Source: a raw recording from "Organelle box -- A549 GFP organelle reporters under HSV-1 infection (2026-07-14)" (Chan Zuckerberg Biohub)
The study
Live A549 human lung adenocarcinoma cells, each well carrying one GFP-tagged organelle marker, are left uninfected or infected with mCherry-tagged herpes simplex virus 1 (HSV-1) at MOI 3 and imaged every 3 h on a spinning-disk confocal.

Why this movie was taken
It is one infected field (well D3) of a collection that pairs organelle reporters with infection; this marker has 32 infected and 18 uninfected fields. It was not chosen for what it shows. Top left: GFP, labelled ATG101 (autophagosome formation sites), but the name is doubtful: the pattern matches EDC4 (P-bodies) on other plates, so lines may have been swapped. Top right: label-free phase. Bottom left: viral mCherry, which fills infected cells. Bottom right: Hoechst (DNA). GFP is a maximum projection that may not span the cells' whole depth; the other panels are single planes. Six frames, at 0, 3, 6, 9, 12 and 15 h after virus addition; 0.351 µm per pixel. Contrast is fixed, with gamma 0.7 for fluorescence; bright parts can saturate. Bleaching, drift and focus are uncorrected. Cells can move, divide or detach unseen between frames.

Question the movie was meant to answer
Do the GFP pattern, cell shape, nuclear DNA and viral mCherry signal change over 15 h after virus addition, and if so, when and in which cells?

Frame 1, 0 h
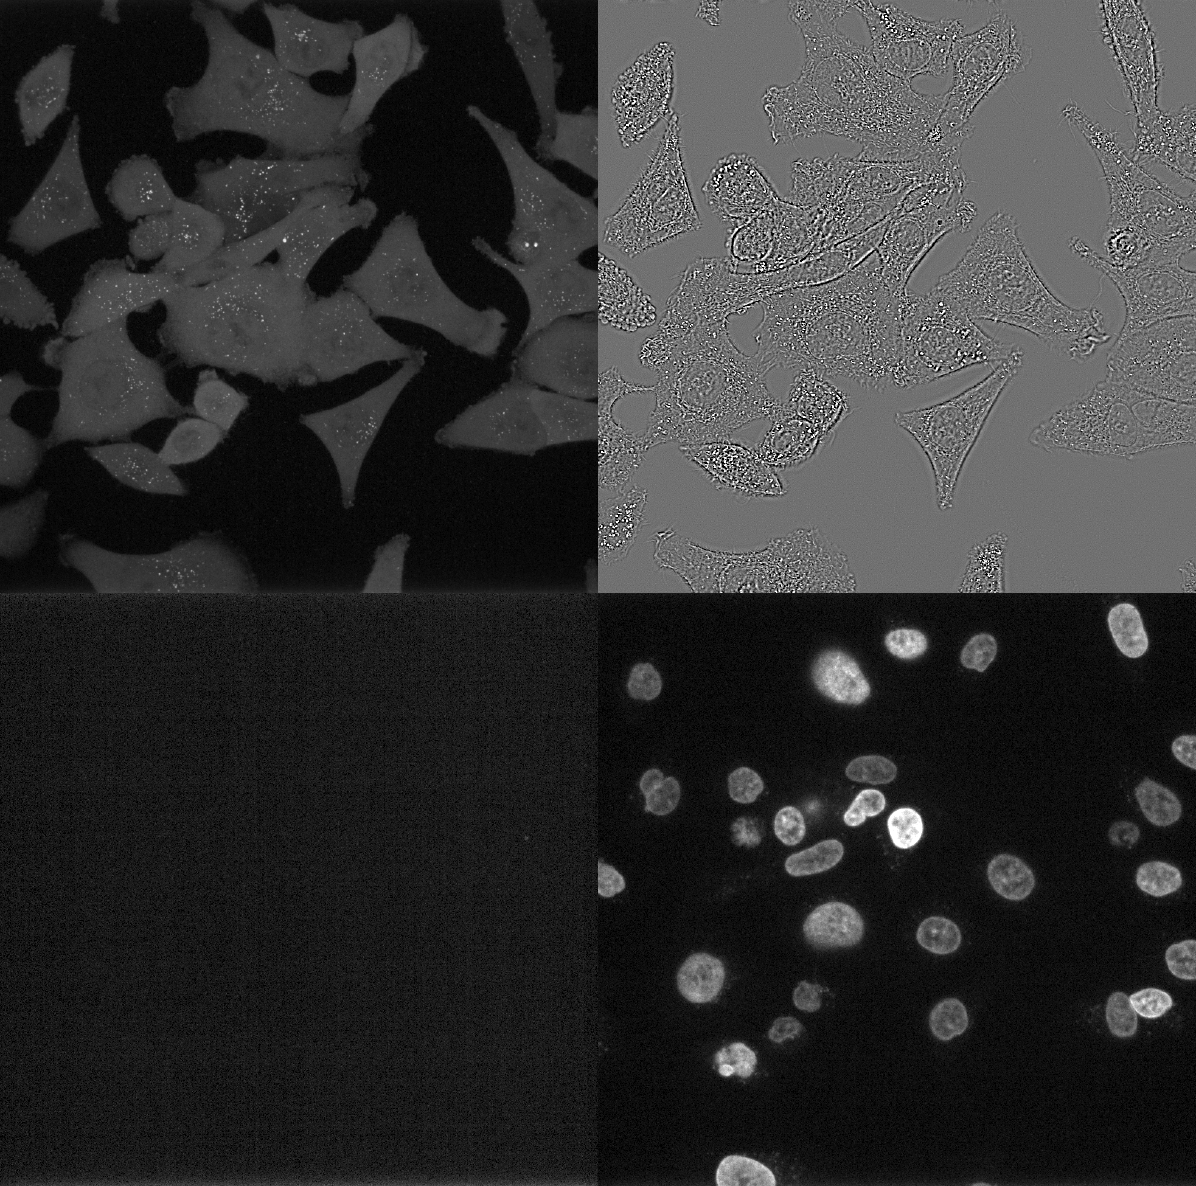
These A549 cells are epithelial tumour cells that are about to become hosts for HSV-1. In other work, the capsid docks at a nuclear pore and releases its DNA, immediate-early genes switch on within hours, and viral replication compartments then grow in the nucleus and push host chromatin aside. The mCherry reporter should light up only once a cell expresses viral genes.

The GFP protein sits in two pools, a diffuse one through the cell body and discrete cytoplasmic puncta. If it is EDC4, the puncta are P-bodies, RNA–protein condensates of decapping factors and untranslated mRNA, which could respond to the viral nuclease vhs as it cuts mRNAs. If it is ATG101, they are sites where the ULK1 complex starts autophagosomes, a pathway HSV-1 restrains through ICP34.5. This frame alone cannot settle which.

The population still looks uninfected: mCherry is at background, and most cells are spread and adherent, with tapered ends. Puncta already range from many to few per cell, so later changes must be judged cell by cell. Most nuclei are oval with interphase chromatin, but one is unusually bright, another is lobed with condensed pieces, and a rounded cell in the cluster has coarse chromatin, possibly entering mitosis. With no viral signal yet, these probably reflect normal culture variation.

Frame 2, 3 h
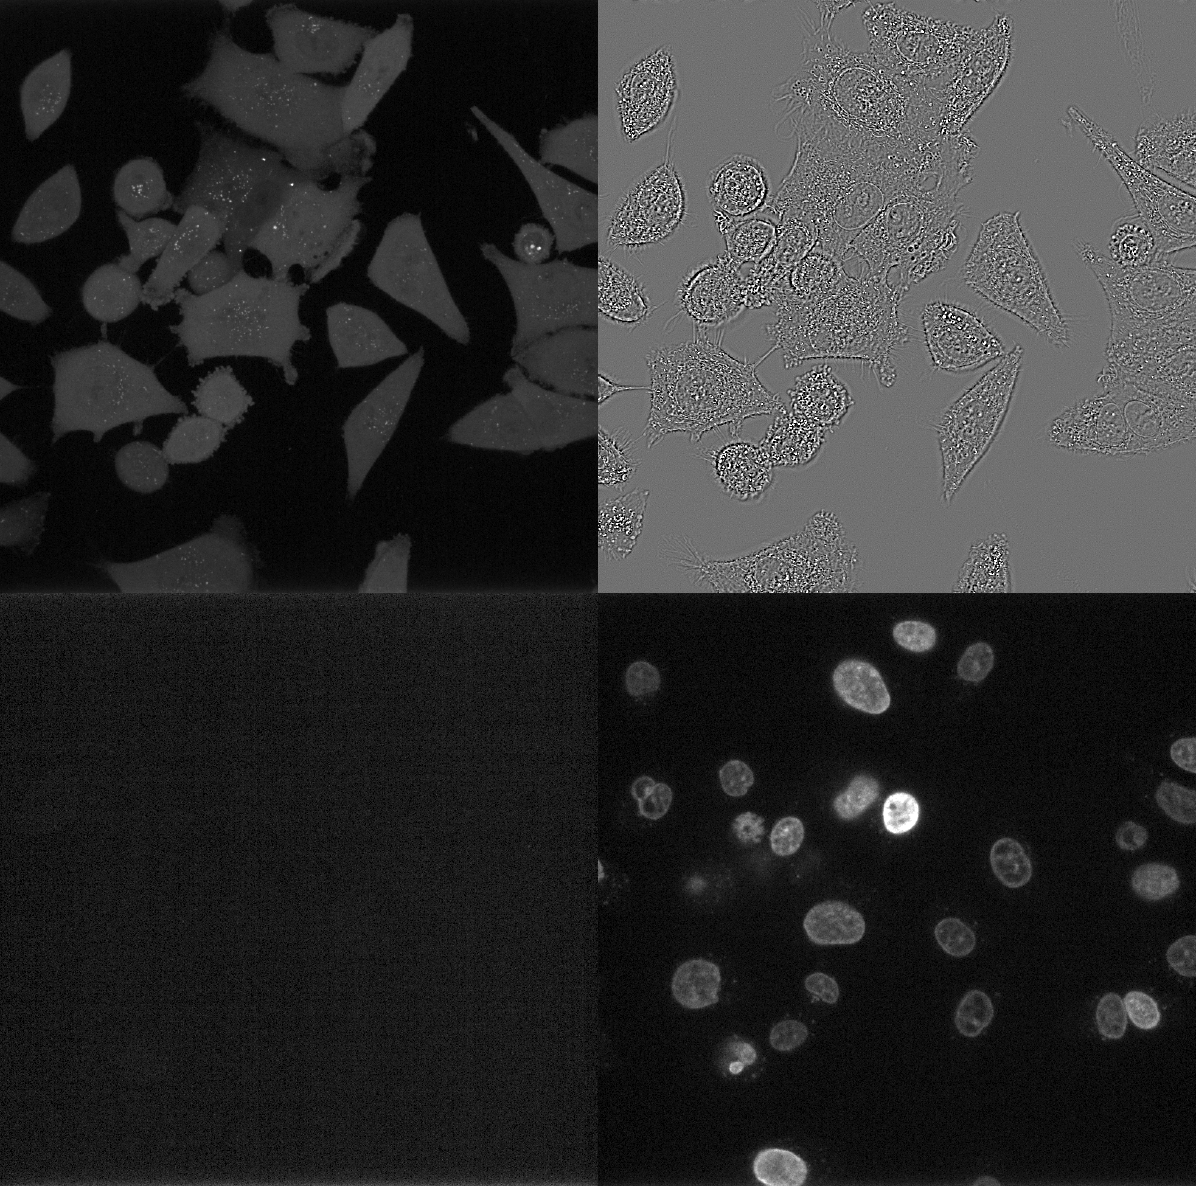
The cells are pulling in their edges and loosening contacts, just as the first viral reporter reaches the limit of detection. The central group has opened gaps, several cells have rounded, and others trail thin fibres, probably retraction fibres still stuck to the substrate. One elongated cell has left its place, leaving faint strands. The area covered by cells drops by about a fifth, whereas uninfected fields of the same experiment spread over this interval. Infection, through entry or the earliest viral genes, therefore probably weakens adhesion or raises contractility; medium change or imaging stress alone should have affected the uninfected cells too. Three cells already carry a trace of mCherry, most evident in a tapered cell near the edge of the field; the rest stay at background, so most infected cells cannot yet be picked out.

Puncta are fewer or fainter in several spread cells but persist in parts of the upper cluster. Some may be dissolving into the diffuse pool, but puncta also drop over these 3 h in some uninfected fields, so this loss cannot be put down to the virus.

Several nuclei show dimmer interiors with a clearer rim, possibly early chromatin rearrangement, but sharper focus could look similar. The coarse-chromatin nucleus remains clumped and undivided after 3 h, so normal mitotic entry now looks less likely than arrest or an abnormal nucleus.

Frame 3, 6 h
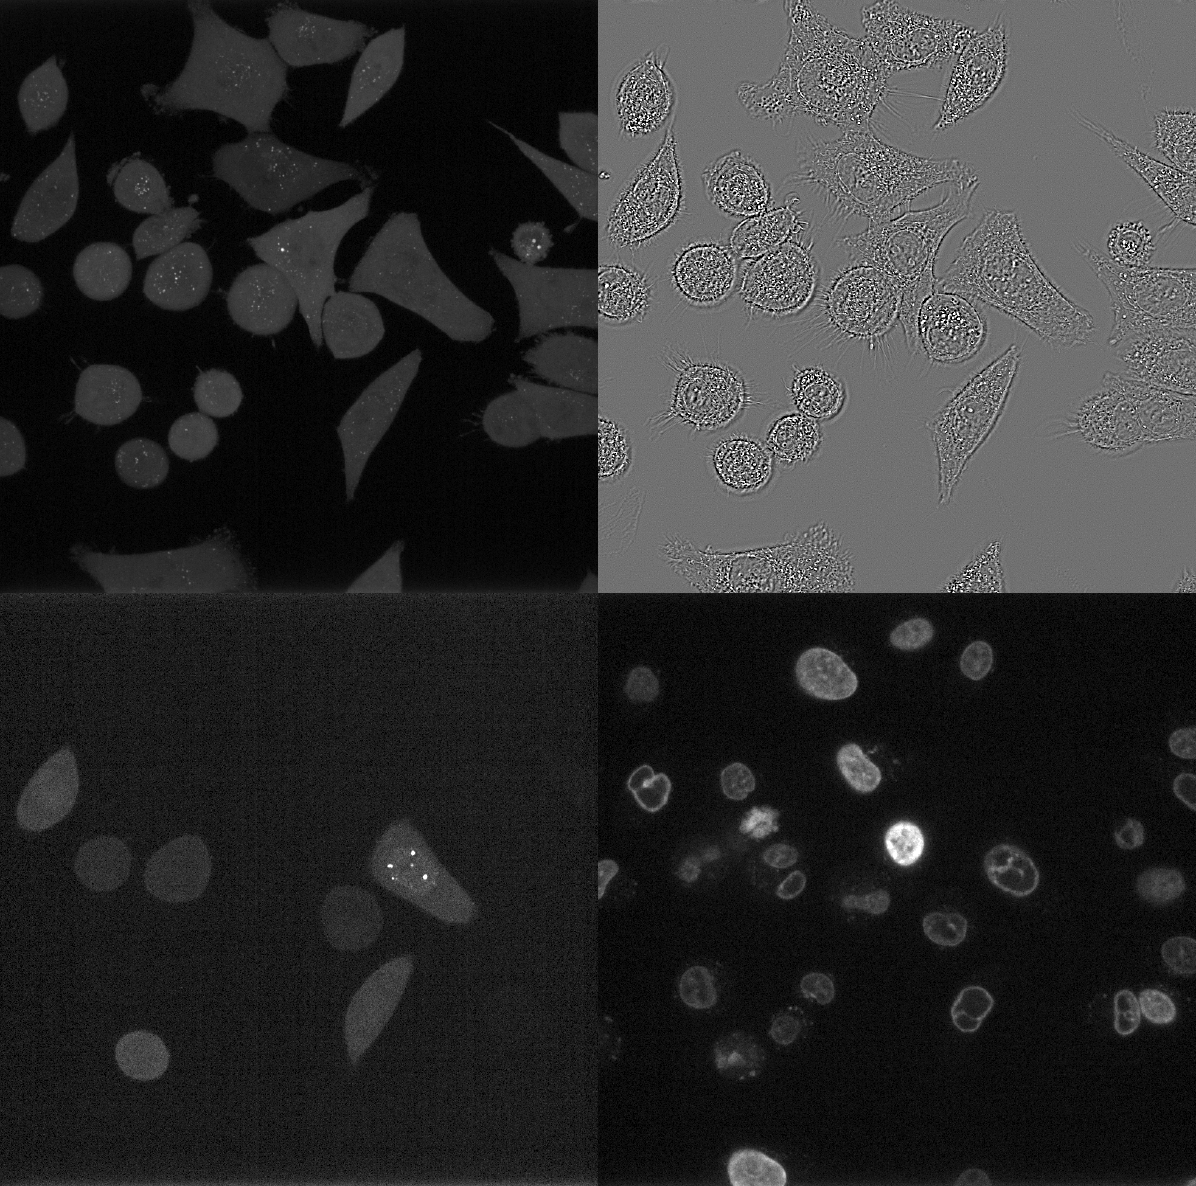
HSV-1 gene expression has now clearly crossed the detection threshold in seven cells; two others show a trace of mCherry and the remaining neighbours stay at background. In several of these cells the chromatin is remodelled: Hoechst has left most of the nuclear interior and lines the rim or crosses as thin septa, as expected if growing replication compartments displace host DNA. Three of these nuclei already had dimmer centres at 3 h, so that was probably early chromatin rearrangement rather than focus. One similarly hollowed nucleus belongs to a touching-pair cell whose mCherry is only barely above background, which suggests that remodelling can run ahead of strong reporter signal.

One infected cell also has compact mCherry foci over or beside its nucleus. They may be viral assemblies or protein aggregates; without the tagged protein's identity, their nature is open.

Rounding does not track mCherry: formerly broad cells have rounded without signal, while the cell with foci has spread wider. GFP puncta are sparse in that cell but persist in a rounded infected one, so infection has not uniformly removed them.

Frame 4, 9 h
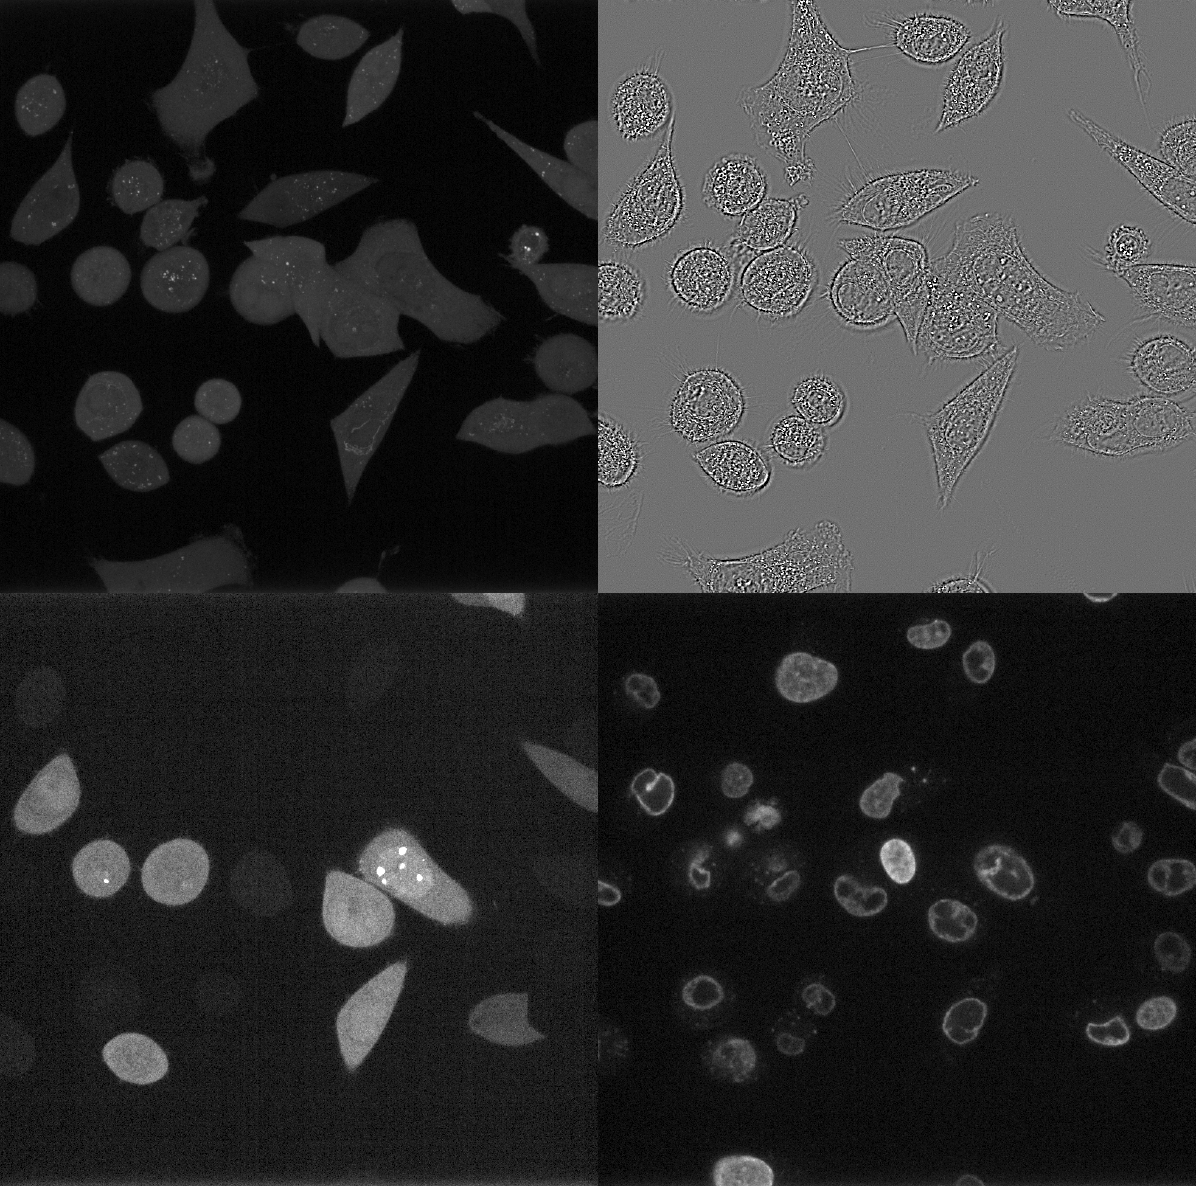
HSV-1 gene expression is accelerating and asynchronous: the cells positive at 6 h are now much brighter, while several neighbours are just crossing detection. Hollowed, rim-lined nuclei appear in some of these faint cells, which strengthens the idea that chromatin remodelling precedes strong reporter signal, probably as replication compartments expand. In one touching pair, the mCherry-positive cell has a crescent of marginal chromatin while its negative neighbour keeps a filled nucleus.

The compact mCherry foci have grown in the spread cell, where the nuclear region is also brighter, and a new focus appears over the nucleus of a rounded infected cell. This favours nuclear viral assemblies, though aggregates remain possible.

GFP now forms curved perinuclear streaks in the infected spindle cell and short ones in that positive partner, while another infected cell keeps coarse puncta. Remodelled membranes or marker redistribution could explain the streaks.

Two infected cells have lost their round shape, so rounding is reversible, while a broad mCherry-negative cell has narrowed.

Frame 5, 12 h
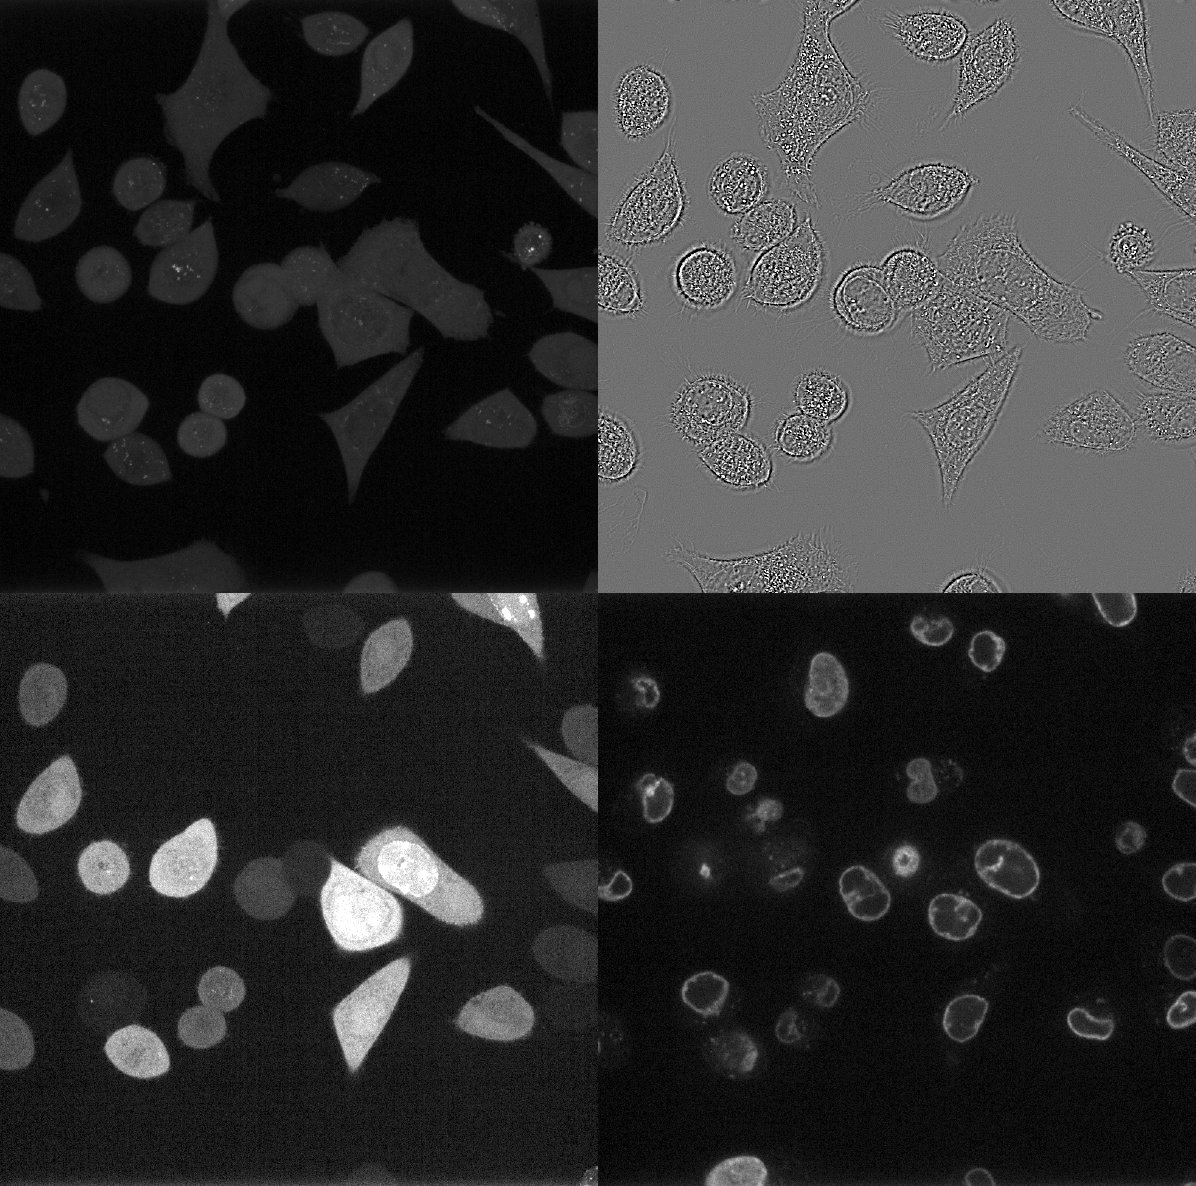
HSV-1 gene expression is spreading through most of the field, with cells at different stages. Early positives have brightened further. The upper lens-shaped cell, faint at 9 h, is now clearly positive, and so are both cells of the small touching pair, of which only one was faintly detectable before. The large spread cell near the top still lacks mCherry and keeps a filled nucleus, so it is uninfected or delayed.

In the spread infected cell, the foci have given way to a bright nucleus with small dark gaps, while host chromatin retreats further to the rim. The nuclear assemblies probably dispersed or merged as protein accumulated, though saturation or focal plane could hide them. The focus in a rounded cell has also nearly faded into its brighter surroundings, while a cell at the edge of the field now shows foci, which argues against permanent aggregates.

The larger pair's formerly negative partner now has rim-lined chromatin with little mCherry, again suggesting remodelling comes first. One central cell rounds as its bright nucleus shrinks, possibly condensation, and its mCherry has just become detectable.

The spindle cell's GFP streaks have largely faded, so they were not a lasting structure in that cell. Fine GFP threads instead tangle around the hollow nucleus of the barely positive partner, and coarse puncta persist in the teardrop-shaped cell. Threads may therefore be a passing stage that cells reach at different times.

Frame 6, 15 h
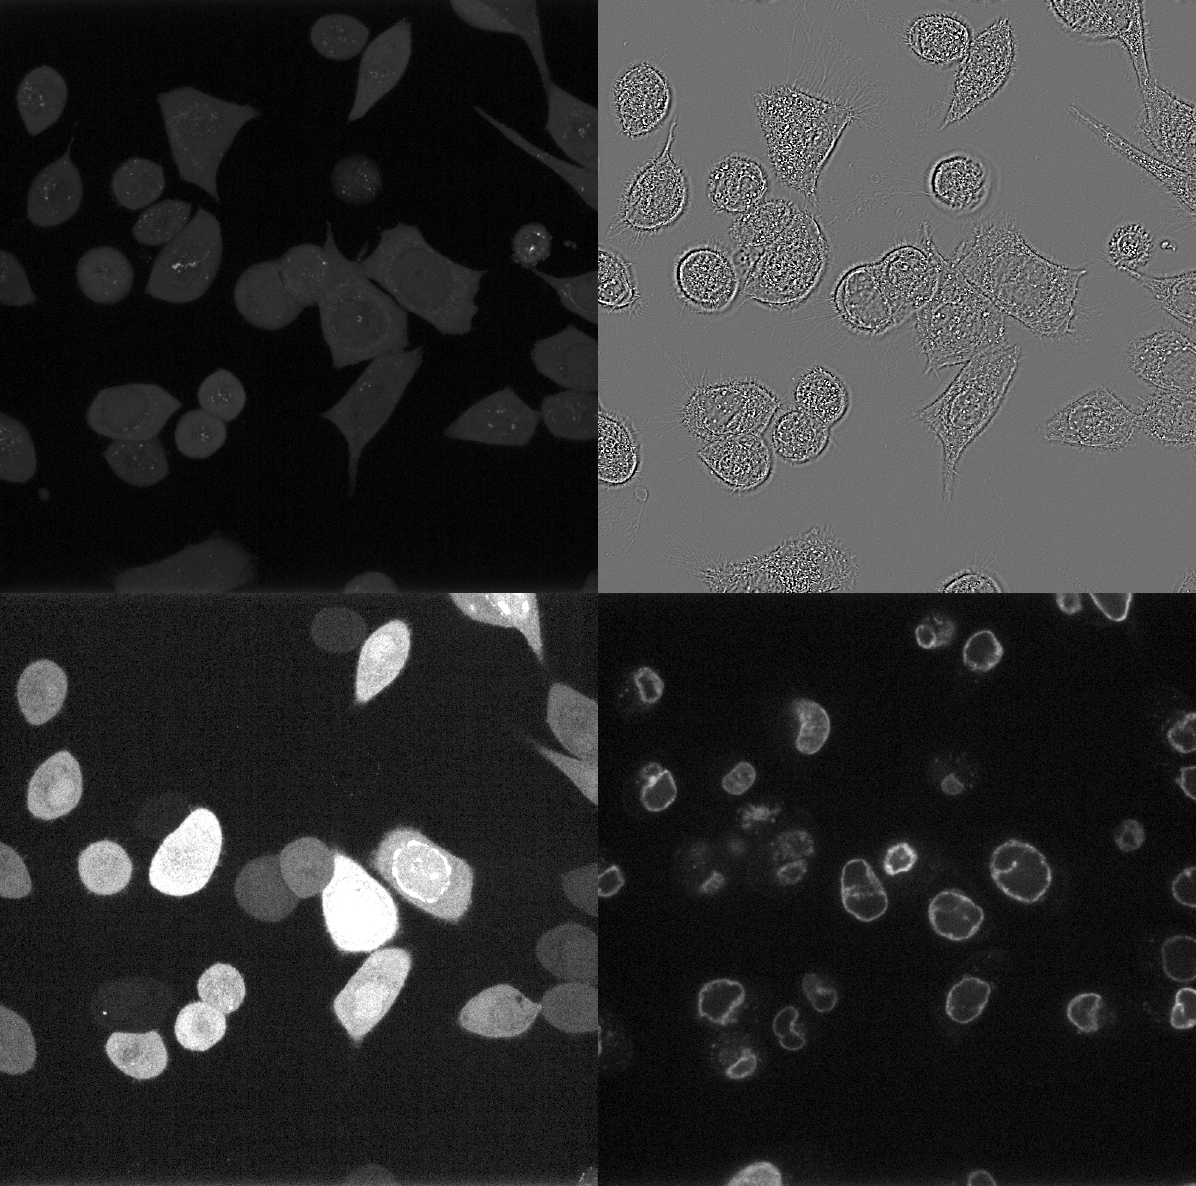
HSV-1 gene expression is still climbing, most steeply in late starters, and in the most advanced spread cell the viral product is being repartitioned. Its mCherry, bright across the nucleus at 12 h, now forms a broken band along the nuclear edge around a slightly dimmer interior. Capsid assembly and egress at the envelope could do this, but that depends on which protein is tagged. The small touching pair has brightened strongly, and the spindle cell now enriches mCherry in its nucleus.

The central rounded cell gains mCherry while its compact nucleus opens into a ring, so the condensation suggested at 12 h now looks more like viral remodelling than death. The hollow-nucleus partner, barely positive at 12 h, is now clearly positive, so there remodelling came first and the reporter followed. Another rim-lined cell, beside the small pair, has stayed barely positive since 9 h, and its infection may be stalled. The cell with persistently clumped chromatin now shows faint mCherry too.

In the teardrop-shaped cell, coarse GFP puncta have given way to curved streaks, and a weakly positive cell at the edge of the field has a curved streak beside its nucleus. Fine threads also appear near the nucleus of the large upper cell, which lacks mCherry. Clustering along a membrane or filament could produce them.

Two mCherry-negative cells also change shape: one rounds up with a smaller nuclear profile, and the large upper cell retracts, leaving fibres. Shape is therefore a poor guide to reporter expression.

